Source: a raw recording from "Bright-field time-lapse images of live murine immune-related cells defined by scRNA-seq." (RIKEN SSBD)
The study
The depositors filmed single live mouse cells in bright field, then isolated each with an automated cell picker and profiled it by single-cell RNA sequencing, which gave its type. One set covers three cell lines (T cell, leukemia, hematopoietic progenitor), the other primary blood CD4+ T, CD8+ T and B cells. The collection pairs the label-free movie of each cell with its sequencing-defined type.

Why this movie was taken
It is one recording of many, not chosen for any event, and may be uneventful. It shows one cell assigned to the T cell line, imaged in a mixture of the three lines (inferred from the file name). Nikon Ti2-E inverted microscope, 20x objective, one focal plane, greyscale transmitted light; brightness is optical contrast and depends on focus, with no reporter. 30 frames, 1 min apart, 0 to 29 min. Field 32 x 32 µm, enlarged 4x to 400 x 400 px (0.08 µm per pixel; original 0.32), fixed contrast, no frames dropped or averaged. The crop appears re-centred on the cell (inferred), so travel cannot be read. No treatment is recorded; medium, temperature and substrate are unknown.

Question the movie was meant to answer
What do the outline, size and internal texture of this cell look like in bright field, and do they change over 29 min?

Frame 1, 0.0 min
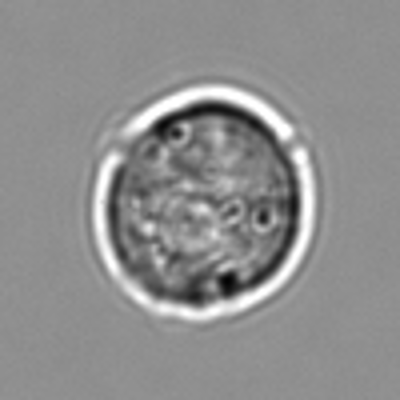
This is a single mouse cell of a T cell line, a lymphoid cell adapted to continuous growth and division in culture. In such cells a large nucleus usually fills much of the volume, with mitochondria, endosomes and lipid droplets packed into the cytoplasm around it. A contractile cortex of actin and myosin under the membrane sets the outline: even tension keeps the cell round, while local weakening or actin assembly lets it bulge or send out a protrusion. The movie asks how stable that outline, size and interior remain over 29 min, before sequencing identifies the cell.

Now the cell is rounded and unpolarised, with no leading edge or trailing uropod, and it measures about 15.5 by 16.7 µm inside its refractive rim. That is large beside a naive blood T cell (about 209 µm³, so roughly 7.4 µm across, in human blood [PMC10225623]) and fits a growing line. The rim is continuous except at two opposite shoulders, where it breaks beneath a broad cap; this may be a shallow bulge of cortex, though one focal plane cannot settle it. Several compact, ringed granules are probably lipid droplets or vesicles. No nuclear boundary is clear, so the mottled centre cannot reveal cell-cycle stage. The well-defined edge and absence of large blebs suggest an intact cell.

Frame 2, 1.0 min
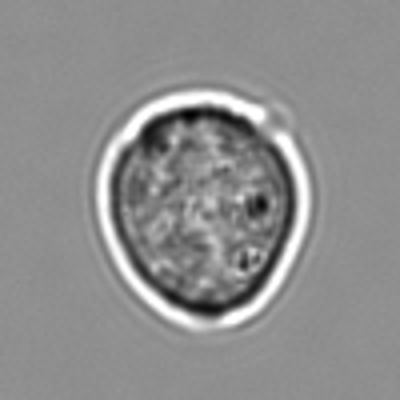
The cell is remodelling its cortex within a minute, going from nearly round to egg-shaped. The end opposite the cap now tapers, and the body is about 14-15 µm wide by 16-17 µm long. Uneven actomyosin tension, drawing the flanks in while the cap stays broad, would do this without any change in volume. A freely suspended cell that rolled would also show a new profile, so one step cannot separate the two.

The cap has narrowed. One shoulder has closed into a continuous rim, while the other remains broken and carries a faint, thin-walled bump about 1-2 µm across, probably a small bleb or ruffle. The edge also thins at the tapered tip, so the outline is no longer entirely smooth.

Inside, the granules have been rearranged: the ringed pair under the cap and the dark body at the opposite edge are no longer recognisable, and a cluster now lies near the tapering flank. Cytoplasmic flow, organelle transport or rotation through the focal plane could each explain this; only the dark granule at the side plausibly persists.

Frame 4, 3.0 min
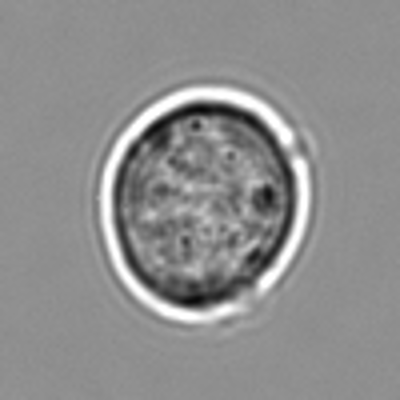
The cell is relaxing its taper while its cortex stays active in small patches. The narrow end blunts by 2 min and is broadly rounded at 3 min, leaving an oval body about 14.7 µm wide and 16.7 µm long. The body shortens by only about 0.5 µm between 2 and 3 min, with little change in width, so tension is probably redistributing around the cortex; one focal plane cannot show whether volume changed.

The thin-walled bump persists, but flattens and shifts about 3 µm along the flank, mostly after 2 min. The dark side granule and the cluster near the tapering flank stay within about 1 µm of their places, so simple in-plane rotation does not explain the shift. The bump is probably a travelling ruffle, or a bleb shrinking as another forms beside it.

By 3 min a second break opens beside that cluster, with a faint bulge outside it. It was absent at 2 min, so the membrane there probably lifted or ruffled within a minute. Neither bulge has grown into a dominant front, so the cell remains unpolarised.

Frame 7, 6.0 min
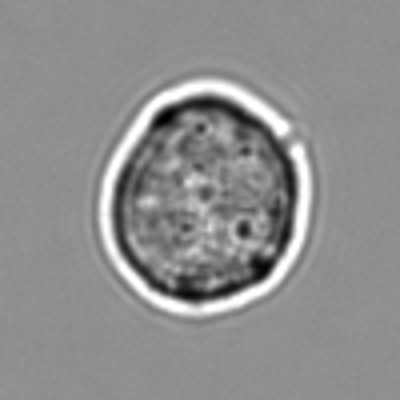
The cell is narrowing its cap while its overall size holds: the body stays about 14.7 µm wide and 16.7 µm long, but by 6 min both flanks beside the cap have straightened, leaving an angular shoulder on one side. Uneven cortical contraction or actin assembly probably produces this, although rolling of an already irregular cell could contribute.

The cell edge changes within single minutes. The break near the cap appears about 4 µm closer to the cap at 4 min, then back down the flank by 6 min, while the opposite break closes, reopens at 5 min and closes again. This weakens my steady travelling-ruffle reading; repeated small blebs or ruffles at favoured sites fit better, with focus possibly adding to the flicker. A dark body appears against the membrane beside that opposite break at 5 min and remains after it closes, so it is not simply part of the bulge.

Deeper inside, the dark side granule fades by 5 min, and a ringed granule stands out, darkening by 6 min. Organelle movement or rotation through focus is likelier than new granule formation. No sustained protrusion has formed.

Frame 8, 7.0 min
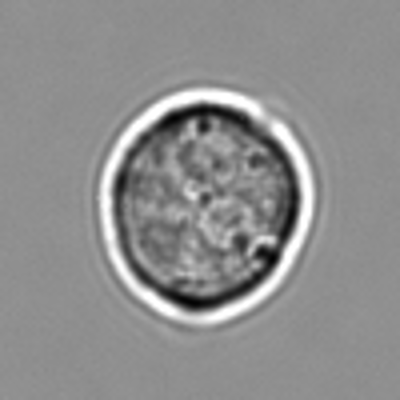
The cell is releasing the tension that had squared off its cap: the angular shoulder rounds out within this minute, while the opposite end draws to a shallow point. The body stays about 15 µm wide and 16.6 µm long, so contraction has probably shifted around the cortex without a detectable size change. Several granules, under the cap, near the centre and along the flank, can be matched within about 1 µm, making a large roll an unlikely cause this time.

The break near the cap moves nearly 3 µm back toward it and partly closes, with a faint bulge outside. This return again fits short-lived blebs or ruffles at a favoured region better than steady travel.

By the granule cluster, the flank is slightly flattened or indented, and a dark body now has a bright crescent. It could be a vesicle near the membrane or a small fold; the deeper ringed granule fades, so focus probably contributes. Inward of these bodies, a grainy ring about 4 µm across can now be made out, perhaps an organelle or part of the nucleus coming into focus.

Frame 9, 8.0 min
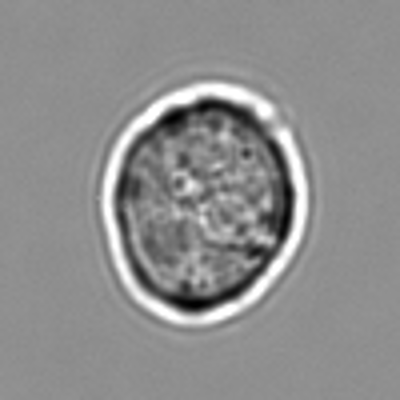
The cell is elongating again as its flanks draw in: over this minute the body narrows from about 14.9 to 14.5 µm and lengthens from about 16.6 to 17.1 µm along the cap-to-tip axis. Stronger cortical tension around the middle would do this at roughly constant volume, though a slight tilt of an egg-shaped cell could look similar. One side of the cap flattens into a shallow, wavy edge, so contraction there is probably patchy.

The break near the cap stays within about 1 µm of its place but becomes a clearer notch, with only a faint bulge outside, which again suggests a favoured site that reopens without growing.

By the granule cluster, the flank smooths, and the dark body and its crescent give way to a dark streak reaching about 4 µm inward. The streak follows the tip-facing border of the grainy 4 µm ring, which persists, so it is probably the shaded edge of that rounded structure together with a neighbouring body rather than a membrane fold. The granule under the cap fades while a ringed one appears near the centre, probably through movement in or out of focus.

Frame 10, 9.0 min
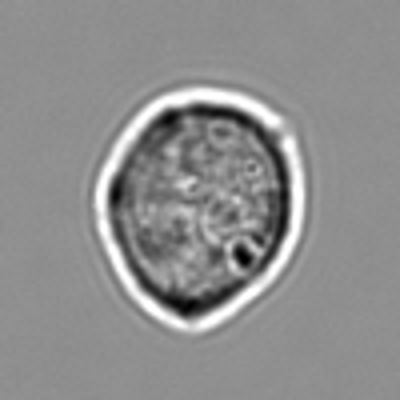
The cell is drawing its tapered end into a sharper point without a measurable change in size: the body remains about 14.5 µm wide and 17 µm long. The flanks leading to the tip straighten, the wavy cap edge smooths, and the flank opposite the granule cluster forms a blunt corner. Contraction has probably spread along straighter stretches of cortex, leaving corners between them; the tip is still too shallow to call a uropod.

By the granule cluster, a compact dark body about 2 µm long with a bright surround stands out where the streak ended, and a smaller dark patch lies between it and the membrane. Its similarity to the body at 7 min favours a vesicle or droplet changing focus or orientation. Just inward of it, the rounded 4 µm region keeps its place, its curved border now a partial arc.

The dark granule below the break gains a ring but moves only about 1 µm, as does the break itself, arguing against a large roll.

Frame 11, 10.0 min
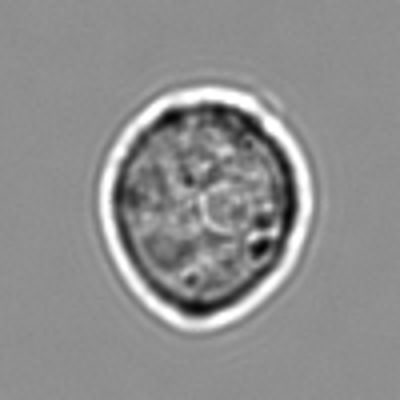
The cell is easing the corners in its cortex: the tip blunts and the side corner rounds out while the body stays about 14.8 µm wide and 17 µm long. Contraction has probably evened out again, with no sign of a developing uropod. The break beside the cap closes, leaving only a faint bulge outside, about 2.5 µm nearer the cap.

Inside, several structures shift together. The dark body by the granule cluster and its smaller neighbour each move about 1.3 µm, and a ringed granule may move similarly toward the cap. The contents as a whole fit a turn of roughly 12-14°, and the edge break shifts the same way by about as much, so a turn of the whole cell fits better than separate organelle transport. The tip does not follow, but its position is set by where the cortex contracts. The dark pair is now clearly two bodies, so my single-vesicle reading at 9 min was too simple; two neighbouring vesicles or droplets are likelier.

The curved boundary of the 4 µm region is more complete; it could be a vacuole or part of the nucleus. A small granule near the tip probably came into focus.

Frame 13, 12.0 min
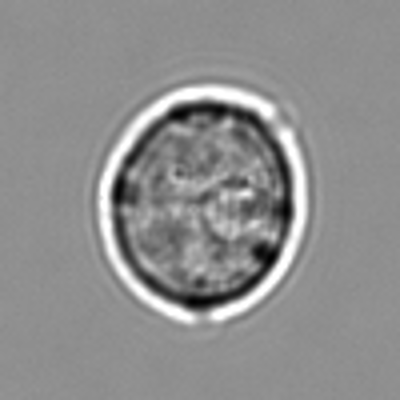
The cell is rounding its tapered end while its membrane becomes active at two sites. The tip is broadly rounded by 11 min, and the body shortens from about 17.2 to 16.7 µm with its width still near 14.6 µm, probably as cortical tension evens out. By 12 min the cell edge breaks at the tip, with a faint bulge outside, and reopens beside the cap. Small blebs or ruffles fit both; the edge also thinned at the tip at 1 min, so the tip is a second active site, not a quiet, uropod-like rear.

The larger dark body shifts a little under 1 µm outward until it touches the membrane. Its smaller neighbour is lost by 11 min, either beside the membrane or out of focus. The granule near the tip stays within 1 µm, arguing against a large roll.

The 4 µm rounded region breaks up at 11 min, then reappears in place with a textured interior and a partly dark edge. Focus probably contributes, but the texture weakens the clear-vacuole reading; a nuclear lobe or organelle cluster is possible.

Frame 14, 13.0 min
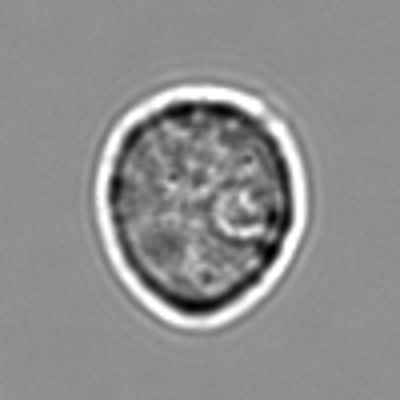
The cell is tapering again while its active membrane sites quieten. The flanks, especially the one by the granule cluster, straighten toward a shallow point, leaving a blunt corner beside the dark body. The length rises by about 0.5 µm, to 17.2 µm, with the width still near 14.7 µm. Uneven cortical contraction probably does this, repeating the reversible change of 8-9 min. The break at the tip closes within the minute, so that activity was brief; the one beside the cap narrows, less than 1 µm nearer the cap.

Inside, the 4 µm rounded region stays in place but gains a smooth, continuous arc around its inner side, with structure still inside. This favours a bounded compartment over a loose organelle cluster: a nuclear lobe, or a vacuole with contents. Sharper focus could account for the clearer edge, so it need not be newly formed. A dark spot now sits between it and the flank. The central ringed granule and the one near the tip each move less than about 1 µm, arguing against a large roll.

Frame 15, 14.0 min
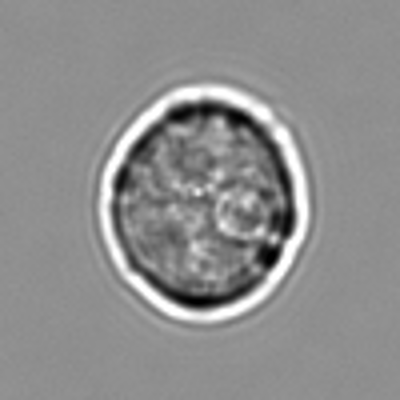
The cell is releasing its latest taper: the tip rounds out and the body shortens slightly, from about 17.2 to 16.8 µm, with its width still near 14.8 µm. The flank opposite the granule cluster meanwhile straightens beside the cap, so contraction has probably shifted there from the tip, in another reversible change. The break beside the cap stays within about 1 µm and remains small.

Inside, the boundary of the 4 µm compartment can now be followed around almost its whole circumference, enclosing mottled material. Its steady size and place strengthen the bounded-compartment reading. A vacuole or large endosome with contents now seems likelier than a nuclear lobe, though its identity remains unproven. The fainter, finer outline suggests a focus change rather than growth.

The dark spot between it and the flank shifts about 0.5 µm outward to the membrane, where the edge bulges slightly, while the larger dark body stays put. The central ringed granule is no longer distinct, probably out of focus.

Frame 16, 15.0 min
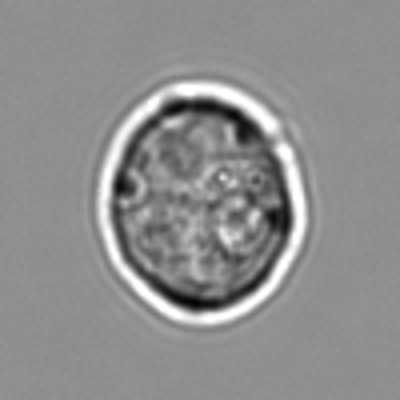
The cell is rearranging its interior and edge within a minute, while its body stays near 14-15 µm wide and about 17 µm long. By the granule cluster, the flank's small bulge smooths as the larger dark body disappears from its place. One dark body remains, close to where the smaller neighbour lay. The larger one may have left focus, or moved about 3 µm toward the cap and merged with the neighbour's position.

The 4 µm compartment stays within about 1 µm, but its smooth boundary breaks into bright patches around a darker centre. That weakens my preference at 14 min for a vacuole; a nuclear lobe or clustered organelles are again open, with focus contributing. A ringed granule now lies between it and the cap, possibly the central one back in focus.

On the opposite flank, a dark body gains a bright crescent, probably a vesicle or shallow membrane fold. The break beside the cap widens and shifts about 1 µm down the flank with a faint bulge outside, fitting another brief bleb or ruffle.

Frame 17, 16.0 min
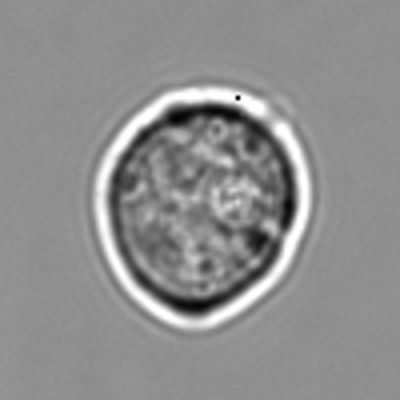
The cell is drawing its tip into a point again: both flanks straighten toward it, especially the one by the granule cluster, while the body stays about 15 µm wide and 17 µm long. Uneven cortical contraction probably does this, in another round of the reversible tapering. A small notch appears in the flank beside the dark body, so the cortex may be pulling inward there, or a shallow fold may be forming.

The contents swing back toward the cap. The 4 µm compartment moves about 2 µm that way, ending about 1 µm capward of where it lay at 14 min, and the break beside the cap returns about 1.5 µm in the same sense. The dark body now by the cluster lies about 1.4 µm inward and capward of the larger body's place at 14 min, again with a bright spot beside it. It is therefore most simply that larger body back in focus, rather than the smaller neighbour moved tipward. A brief roll or tilt of the cell at 15 min, now reversed, fits better than opposed flows.

The dark body on the opposite flank fades almost in place. The compartment is now a patch of fine bright grains without a smooth boundary, further weakening the vacuole reading and favouring an organelle cluster or a nuclear lobe.

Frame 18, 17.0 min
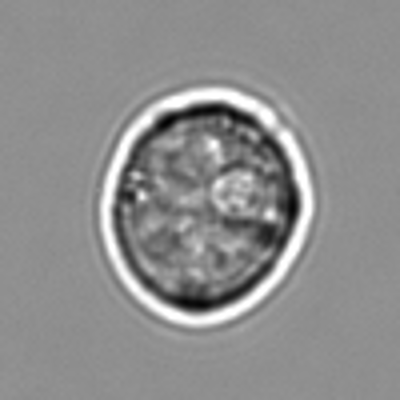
The cell is releasing its latest taper: the tip rounds out and the flank beside the granule cluster bows into a blunt corner, with the body still about 15 µm wide and 17 µm long. Contraction has probably shifted again around the cortex, and the notch there smooths, so it was a brief inward pull rather than a lasting fold.

The contents shift as if turning together. The dark body and the 4 µm compartment move nearly 1 µm toward the cap, the dark body on the opposite flank moves about 1 µm toward the tip, and a granule near the tip moves toward the cluster side. A turn of about 6-8° fits the deep and the outer contents alike. The break beside the cap moves slightly the other way and narrows, so the contents probably turn somewhat independently of the edge activity.

The compartment regains a smooth boundary around mottled contents, which reverses my lean at 16 min toward an organelle cluster; a nuclear lobe or filled vacuole remains possible. A dark streak along its tip-facing side probably reflects focus or displaced organelles.

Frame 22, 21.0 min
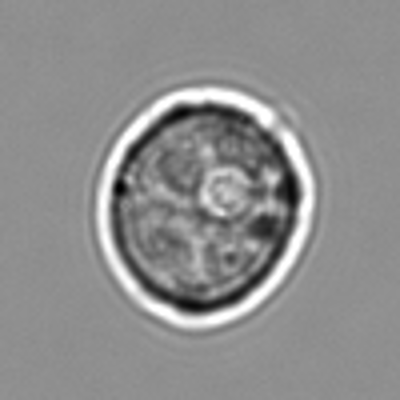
The cell keeps one discrete compartment in place while its cortex goes through another reversible shape change. The 4 µm compartment is fully outlined at 18 min, patchy at 19 and 20, and ringed all the way round at 21, shifting no more than about 1 µm and without growing. My swings between organelle cluster and bounded compartment therefore followed focus or tilt too closely; one persistent structure fits best. Its steady size also argues against a fresh macropinosome, which shrinks over minutes in macrophages [PMC9630563]. A filled vacuole, a nuclear lobe or a large nucleolus remains possible; nucleoli can be detected without stain in other cultured T cells, though by a more sensitive phase method [PMC11169520].

The flank opposite the granule cluster straightens at 18-19 min, narrowing the cap, then rounds somewhat by 21, probably as contraction eases; the body stays about 15 by 17 µm. The break beside the cap shifts about 2 µm toward it at 19 min and is back by 20-21, again fitting brief blebs or ruffles at a favoured site. The dark bodies on both flanks stay within about 1 µm, so the turn at 17 min did not become sustained rotation.

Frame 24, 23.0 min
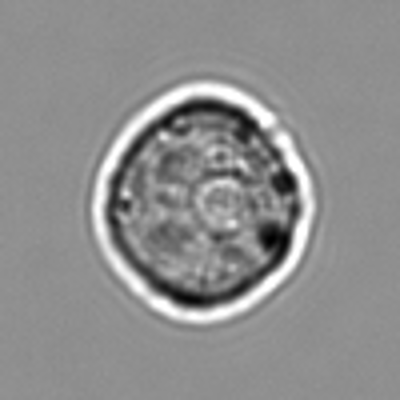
The cell is drawing in both sides of its cap while its size holds: the body stays about 15 by 17 µm, but the flank below the break straightens by 22 min and the opposite one by 23 min, leaving a narrower cap and a lozenge-like outline. Contraction along separate stretches of cortex probably does this, in another round of the shape changes that have so far reversed.

The contents near the cluster shift together. The large dark body there darkens at 22 min and by 23 min has moved about 1 µm toward the tip and outward to the membrane, where the flank flattens slightly, while the 4 µm compartment moves about 1 µm the same way by 22 min and then stays. Local flow or a slight tilt of the cell fits this better than one vesicle moving alone. A second dark body stands out against the membrane nearer the cap by 23 min; nothing shows release from either.

The compartment is again ringed but fainter, and no larger, supporting one persistent structure. A ringed granule sharpens between it and the cap, perhaps a spot seen nearer the cap at 22 min.

The break shifts about 1 µm toward the cap and returns, its outer bulge barely visible by 23 min, so that site remains small.

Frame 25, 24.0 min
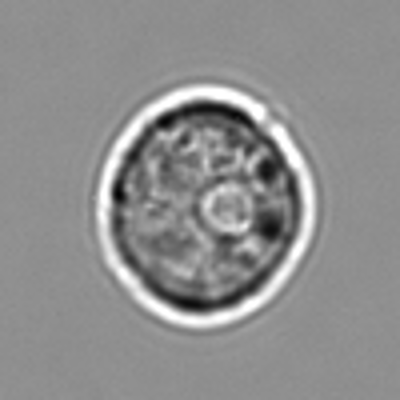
The cell is easing the contraction that drew in its cap: both flanks beside it bow outward within this minute, turning the lozenge into a smoother oval. The body stays about 15 by 17 µm, so tension has probably evened out around the cortex without a detectable size change. The break beside the cap stays within about 1 µm, with its faint outer bulge slightly clearer, again fitting a small bleb or ruffle.

On the cluster side, the dark body nearer the cap moves about 2 µm inward and toward the cap, leaving the membrane, while its neighbour nearer the tip moves about 1 µm toward the cap. The bodies on both flanks thus move capward, and the contents as a whole show no more than a 2-4° turn, so local flow, transport or tilt fits better than a simple in-plane turn. The visible withdrawal argues against the first body's contents having been released at the membrane.

The 4 µm compartment shifts less than 1 µm and regains a crisp, complete ring around mottled contents without growing, further supporting one persistent structure. The ringed granule beneath the cap gives way to fine bright strands, perhaps other organelles entering focus.

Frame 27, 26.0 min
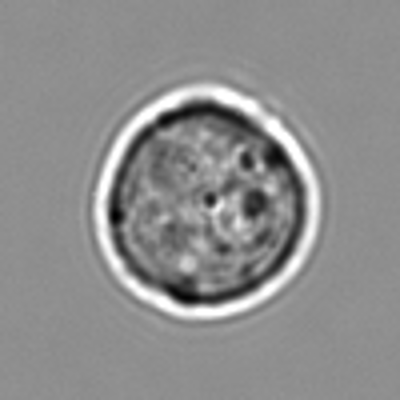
The cell is rounding up as its contents shift, some in opposite directions. Its cluster-side flank bows into a corner and its tip sharpens at 25 min, then both soften by 26 while the cap narrows, leaving the body about 15.5 µm wide and 16.5 µm long. Contraction has probably moved from the tip toward the cap.

The dark body nearer the tip moves about 2 µm inward and toward the cap, over half of it by 25 min, while the one on the opposite flank shifts nearly 2 µm toward the tip. Alone, these outer bodies would fit a turn of about 15°. Between 25 and 26 min, however, a ringed granule under the cap appears to move about 2.5 µm to the centre and a dark body beside it moves about 1 µm toward the tip, against that turn. A roll or tilt partly out of the focal plane, carrying structures at different depths opposite ways, fits better than an in-plane turn; local flow could do the same. The break beside the cap narrows and barely moves.

The 4 µm compartment keeps only an arc, then patches, as the dark body comes to lie over or against it, so overlap and focus are likelier than rupture. A pale spot near the tip probably came into focus.

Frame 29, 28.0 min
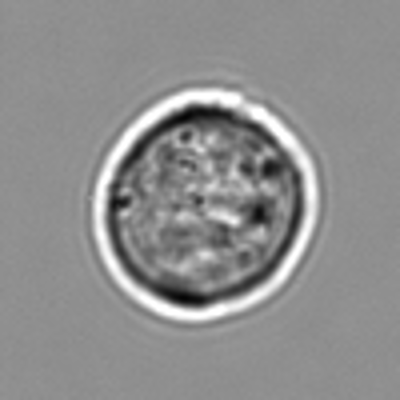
The cell is letting its outer contents swing partly back from their shift at 26 min while its cortex tightens in new places. The dark bodies on the cluster side move about 0.5-1 µm toward the tip. The one on the opposite flank moves about 1 µm toward the cap, and a ringed granule under the cap moves nearly 2 µm toward the cluster side between 27 and 28 min. A back-turn of about 5-8° fits these outer bodies, while the mottled interior turns less, so the contents rock and deform rather than rotate steadily. The break widens at 27 min, then narrows, moving about 1.5 µm toward the cap in all, the opposite way. This makes a simple whole-cell turn unlikely, though a new bleb or ruffle could also shift it.

The cap rounds out by 27 min; by 28 the flank opposite the cluster and the one between cluster and tip straighten, with no clear size change, so contraction has probably shifted again.

A bright bar about 2.5 µm long replaces the patchy compartment. The dark body still lies beside it, so overlap or focus may hide the outline; rupture cannot be inferred.

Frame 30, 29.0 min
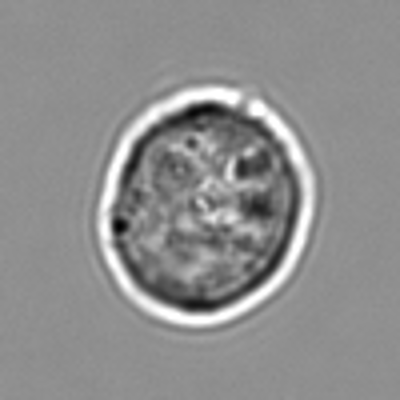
The cell is elongating again as its flanks draw in: the body goes from about 15.3 µm wide and 16.4 µm long to about 14.8 by 16.8 µm. The flank opposite the cluster straightens beside the cap, so uneven cortical contraction probably reshapes it at near-constant volume. The break beside the cap stays put but reopens clearly, with a faint bulge outside, fitting another small bleb or ruffle.

The contents turn again, by about 6-8° and opposite to the swing at 28 min: the cluster-side bodies shift about 0.5-1 µm, mostly toward the cap, and the mottled interior follows. The dark body on the opposite flank slides nearly 2 µm toward the tip along the membrane, about twice what that turn would give, and becomes compact without its bright surround, so local cortical flow or transport probably adds to it. Because the edge break does not turn with them, the contents again move partly independently of the cortex, or the break simply reopens at a fixed weak site. Two cluster-side bodies now overlap beside a bright crescent, though fusion cannot be claimed. The bright bar breaks into patches, and the compartment's outline remains hidden.

Over 29 min, the cell keeps roughly the same size and stays intact, while its outline and interior fluctuate without division or lasting polarity.

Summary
This T-line cell stays rounded probably because a contractile actomyosin cortex holds its membrane under tension; shifting that tension would reshape the cell without changing its volume. The cell starts nearly round (0 min), becomes egg-shaped by 1 min, then repeatedly tapers and relaxes: the tip is drawn in at 8-9, 13 and 16 min and rounds out by 11-12, 14 and 17 min. Later the cap narrows (23 min), eases (24 min), and the cell elongates again (29 min).

A small site beside the cap stays active throughout, probably as recurring blebs or ruffles, while breaks elsewhere on the edge are brief. Inside, a 4 µm compartment is a grainy ring from 7 min, clearly outlined at 14, 18, 21 and 24 min, and hidden among dark bodies after 26 min. The contents turn by about 12-14° together with the edge site at 10 min, by 6-8° at 17 and 29 min, and roll or deform less simply at 26-28 min. The cell does not divide, lyse or form a lasting front or uropod.

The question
The movie answers this partly. The outline is smooth and rounded to oval, and it changes within minutes, mostly reversibly (0, 8, 14, 21 and 29 min). Size nearly holds: the body is about 14.5-15.7 µm wide and 16.5-17 µm long after the first minute. Its projected area is about 3% larger in the last ten minutes than in the first ten, too little to separate growth from focus or rolling. With one ruler, measured across the bright rim, it is larger (about 17 µm) than three other cells of this line (about 11-12 µm), so its size is not typical of those filmed. The interior is mottled and granular and is rearranged continually, most clearly between 0, 21 and 29 min. Some texture change must come from focus or tilt, so organelle movement cannot be fully separated from it. Nuclear shape, cell-cycle stage and travel remain unanswered, and nothing here independently confirms T-cell identity.

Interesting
1. The 4 µm compartment keeps its size for many minutes (14 to 24 min), and another cell of this line shows a similar ring. It could be a large nucleolus, nuclear lobe, filled vacuole or large endosome; nucleoli can be detected without stain in other cultured T cells by a more sensitive method [PMC11169520]. I am fairly sure it is one structure, but unsure of its identity. Live DNA, nucleolar and LysoTracker stains with z-stacks, plus dextran loading, would separate these.

2. One edge site stays active for 29 min. It wanders back and forth by 1-4 µm between minutes and ends about 5 µm nearer the cap than the break on that side at 0 min. Single blebs usually last a minute or two in other cells, so this may be locally weak cortex blebbing repeatedly, or a persistent small protrusion. Confidence is moderate, since focus affects the break. Membrane and F-actin markers imaged every few seconds would distinguish them.

3. The contents rock by roughly 6-14°, once with the edge site (10 min) and at other times without it (17 and 29 min). Whole-cell rolling explains the first; interior movement partly independent of the cortex could explain the others, but tilt remains possible. Confidence is low. Tracking labelled nucleus, centrosome and surface beads in 3D, with and without blebbistatin or nocodazole, would test it.

